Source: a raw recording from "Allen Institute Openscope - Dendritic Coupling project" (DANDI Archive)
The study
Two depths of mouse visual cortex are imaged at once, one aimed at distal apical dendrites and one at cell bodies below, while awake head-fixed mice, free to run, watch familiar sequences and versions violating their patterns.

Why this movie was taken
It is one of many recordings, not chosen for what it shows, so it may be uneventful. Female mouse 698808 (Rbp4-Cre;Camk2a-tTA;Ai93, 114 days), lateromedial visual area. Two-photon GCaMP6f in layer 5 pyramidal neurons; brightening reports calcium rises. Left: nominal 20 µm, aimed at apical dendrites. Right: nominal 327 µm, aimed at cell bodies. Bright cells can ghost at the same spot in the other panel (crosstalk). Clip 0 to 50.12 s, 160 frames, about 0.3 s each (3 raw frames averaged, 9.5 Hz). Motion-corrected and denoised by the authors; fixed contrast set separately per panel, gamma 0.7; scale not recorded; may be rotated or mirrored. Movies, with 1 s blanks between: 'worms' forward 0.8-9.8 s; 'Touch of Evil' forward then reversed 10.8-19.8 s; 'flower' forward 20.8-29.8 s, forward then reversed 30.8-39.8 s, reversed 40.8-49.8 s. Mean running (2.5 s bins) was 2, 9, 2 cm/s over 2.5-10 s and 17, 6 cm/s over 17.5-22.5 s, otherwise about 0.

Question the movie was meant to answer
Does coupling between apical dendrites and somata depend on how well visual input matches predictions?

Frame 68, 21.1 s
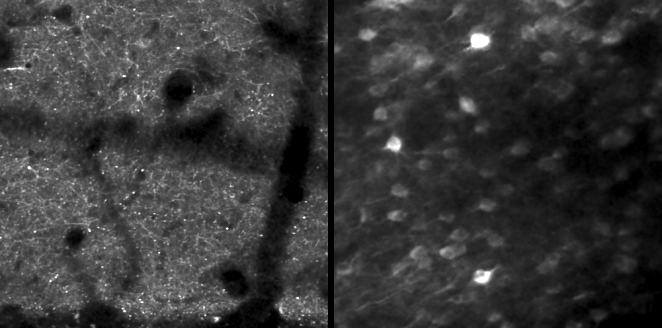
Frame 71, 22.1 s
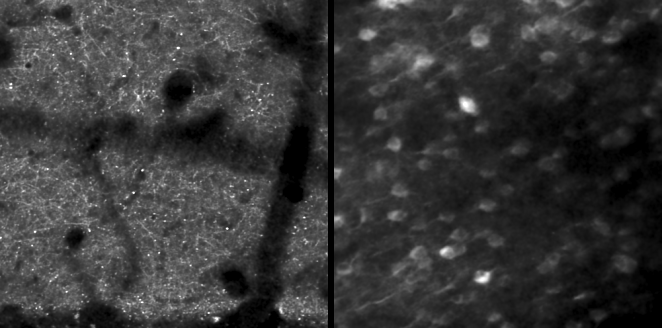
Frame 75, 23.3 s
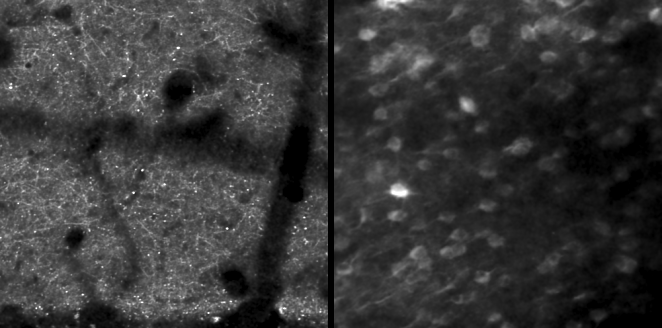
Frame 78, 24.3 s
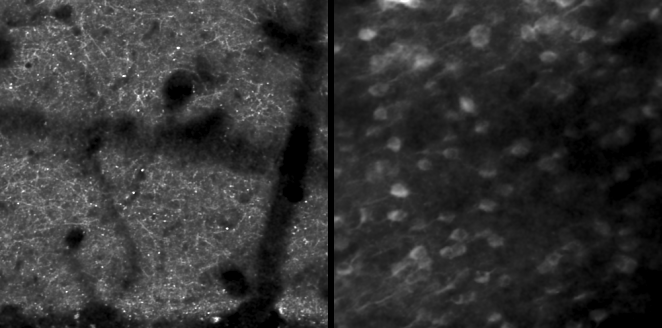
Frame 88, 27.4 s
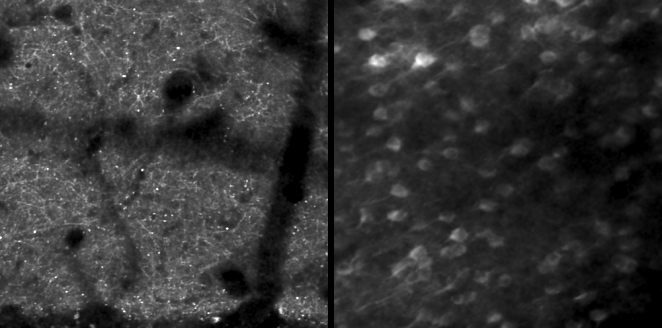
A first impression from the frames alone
One layer 5 soma lights soon after all three 'flower' onsets, more weakly each time. Seen: the same lower soma saturates at 21.1-21.4 s, is moderately bright at 31.2-31.5 s, and appears faintly raised at 41.3 s, roughly 0.3-0.7 s after the onsets at 20.8, 30.8 and 40.8 s. It is not obviously raised in the frames shown after the 'worms' or 'Touch of Evil' onsets. Notes 11 and 17 logged the first two bouts but not their shared timing; the third was missed. The third movie is reversed, so it opens on a different image; if that faint rise is real, an onset or clip-context signal fits better than tuning to one opening frame. Inference: the decline could be repetition adaptation, loss of running (only the first onset had residual running), or chance. Most other cells in the 21.1-21.4 s group do not return at the later onsets.

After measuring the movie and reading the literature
One cortical neuron repeatedly greets the flower movie
One mouse visual-cortex cell lit up within a second of the start of the 'flower' movie in all four forward-opening plays seen (two on each of two days a week apart) and in one of two reversed plays, which looks more like ordinary tuning to the picture content than steady fading with repetition.

What could not be tested comes first. Whether this layer 5 cell in area LM is tuned to pictures, to clip identity or to onsets needs every repeat in the session and the movie frames; neither was available. What follows is one cell in one mouse, over three excerpts of about 50 s.

The observation is correct. The soma rises 156%, 95% and 30% within 0.5-0.7 s of the three flower onsets. The faint third rise belongs to the same soma and is well above noise, though its locking to the onset alone is not significant (p=0.09). Clipping affects mostly the first peak, so the ordering is real. Three-frame averaging and denoising limit timing to about 0.3 s but would not produce these events.

The same cell can be found in two earlier sessions. Seven days earlier it responded at 2 of 2 forward flower onsets, 87% then 101%, in a clip not used to pick it (p=0.0125). Overall it responded at 4 of 4 forward-opening flowers, 1 of 2 reversed flowers and 1 of 9 worms or Touch of Evil onsets (Fisher p=0.007 for the first against the last). Four of those nine come from the 112-day clip, in which the cell never fires and stands out less from its surroundings; without them the count is 1 of 5 and p=0.048.

A fourth main-clip event, 8.7 s into reversed flower, falls where exact reversal would return the opening images. Together these favour sparse tuning to the opening second of flower, at about 65%. That is inference. Against it: the cell also fired at the main reversed onset; forward-then-reversed flower drew nothing at its end; the mirror-time event occurred in 1 of 2 reversed clips, the other being a passing process; and at 107 days the cell fired around a Touch of Evil end and a worms onset after fast running.

Fading with repetition is not supported as a general property: identical back-to-back plays at 107 days gave no decline, and the third main play is a different stimulus. Running or gain fluctuation remains possible.

It is not a population effect. It was the only one of 170 ROIs at 4 of 4, but shifted control windows also yielded 0 to 2 cells at 3 of 4 or more, and another mouse had 0 of 261 at both its flower openings.

No source paper was found. Nearest opened is PMC8397750: sparse movie episodes in V1 that keep timing and change gain over weeks. What remains is one further case in layer 5 of LM.

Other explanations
1. Flower onset or clip-context signal whatever the opening image: about 15%. For: reversed onset at 41.3 s. Against: near-end event unexplained; 112-d reversed onset silent, weakly informative.
2. General luminance, novelty or arousal onset response: about 12%. For: rises after movie ends, 107-d events around a movie end and next onset after fast running. Against: 8 of 9 worms or Touch of Evil onsets without response (4 of 5 without the silent 112-d clip).
3. Chance firing: about 5%. The cell was picked from the main clip; the 107-d clip replicates it.
4. Neighbour, ghost, display or processing artefact: about 3%. The difference images match the soma in all main and 107-d events; the same spot in the dendrite panel changes by at most 19%. Averaging three frames and the authors' denoising blur timing to about 0.3 s or more, and clipping hides the true peak height, but neither would create onset-locked events in one soma in two sessions. Excerpting can: only about 50 s per session were seen, so 4 of 4 may overstate reliability.
Separate question, the decline. Repetition adaptation as a contributor: about 15%. For: 1>2>3 in the main clip, with clipping shrinking the true drop. Against: at 107 d 87% then 101% on identical back-to-back plays, with more clipping in the second (27% then 47%); the third main play is a different stimulus. Running loss or gain fluctuation stays possible: not separable from repeat number in one series of three.

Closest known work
PMC8397750 (opened, passages) is nearest: mouse V1 layer 2/3 cells followed for weeks respond to a repeated movie in sparse episodes stable in time but unstable in gain. Same: a precise episode kept over a week with varying strength. Left as new here: only a single case in layer 5 of LM, with several movies and one reversed-play event.
PMC10619982 (opened, passages): 'movie-fields' in specific movie segments; scrambling frames does not abolish visual-cortical selectivity. Same: segment-selective firing. Differs: electrophysiology, scrambled not reversed.
PMC8397766 (abstract only): progressive drift of V1 responses to naturalistic movies. Differs: V1 populations.
PMC8967903 (abstract only): running changes responses across visual areas; bears on the running rival only.

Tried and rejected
- A 112-d event 8.5 s into reversed flower (6%) first looked like a second near-end response; difference images show a thin process crossing the soma, so it is discarded and the a check 'reversed end' p=0.002 that used it is void.
- The a check p=0.0001 for forward onsets includes the clip from which the cell was picked; the 107-d-only test (p=0.0125) replaces it as evidence.
- Reversed-onset shuffles: p=0.07 (two clips) and p=0.09 (main only).
- Correlation between flower clips across all ROIs was too weak to show whether 'forward then reversed' rewinds.
- A population flower-onset signal: 9, 1, 1 and 3 of 170 ROIs over the four forward openings. Shifted control windows gave 0 to 2 cells at 3 of 4 or more, so across the population one such cell is not an excess.
- In 621603, 17 of 273 ROIs passed near the end of reversed flower but 0 at its onset; that mouse was running near the end, so this is not counted as mirror tuning.

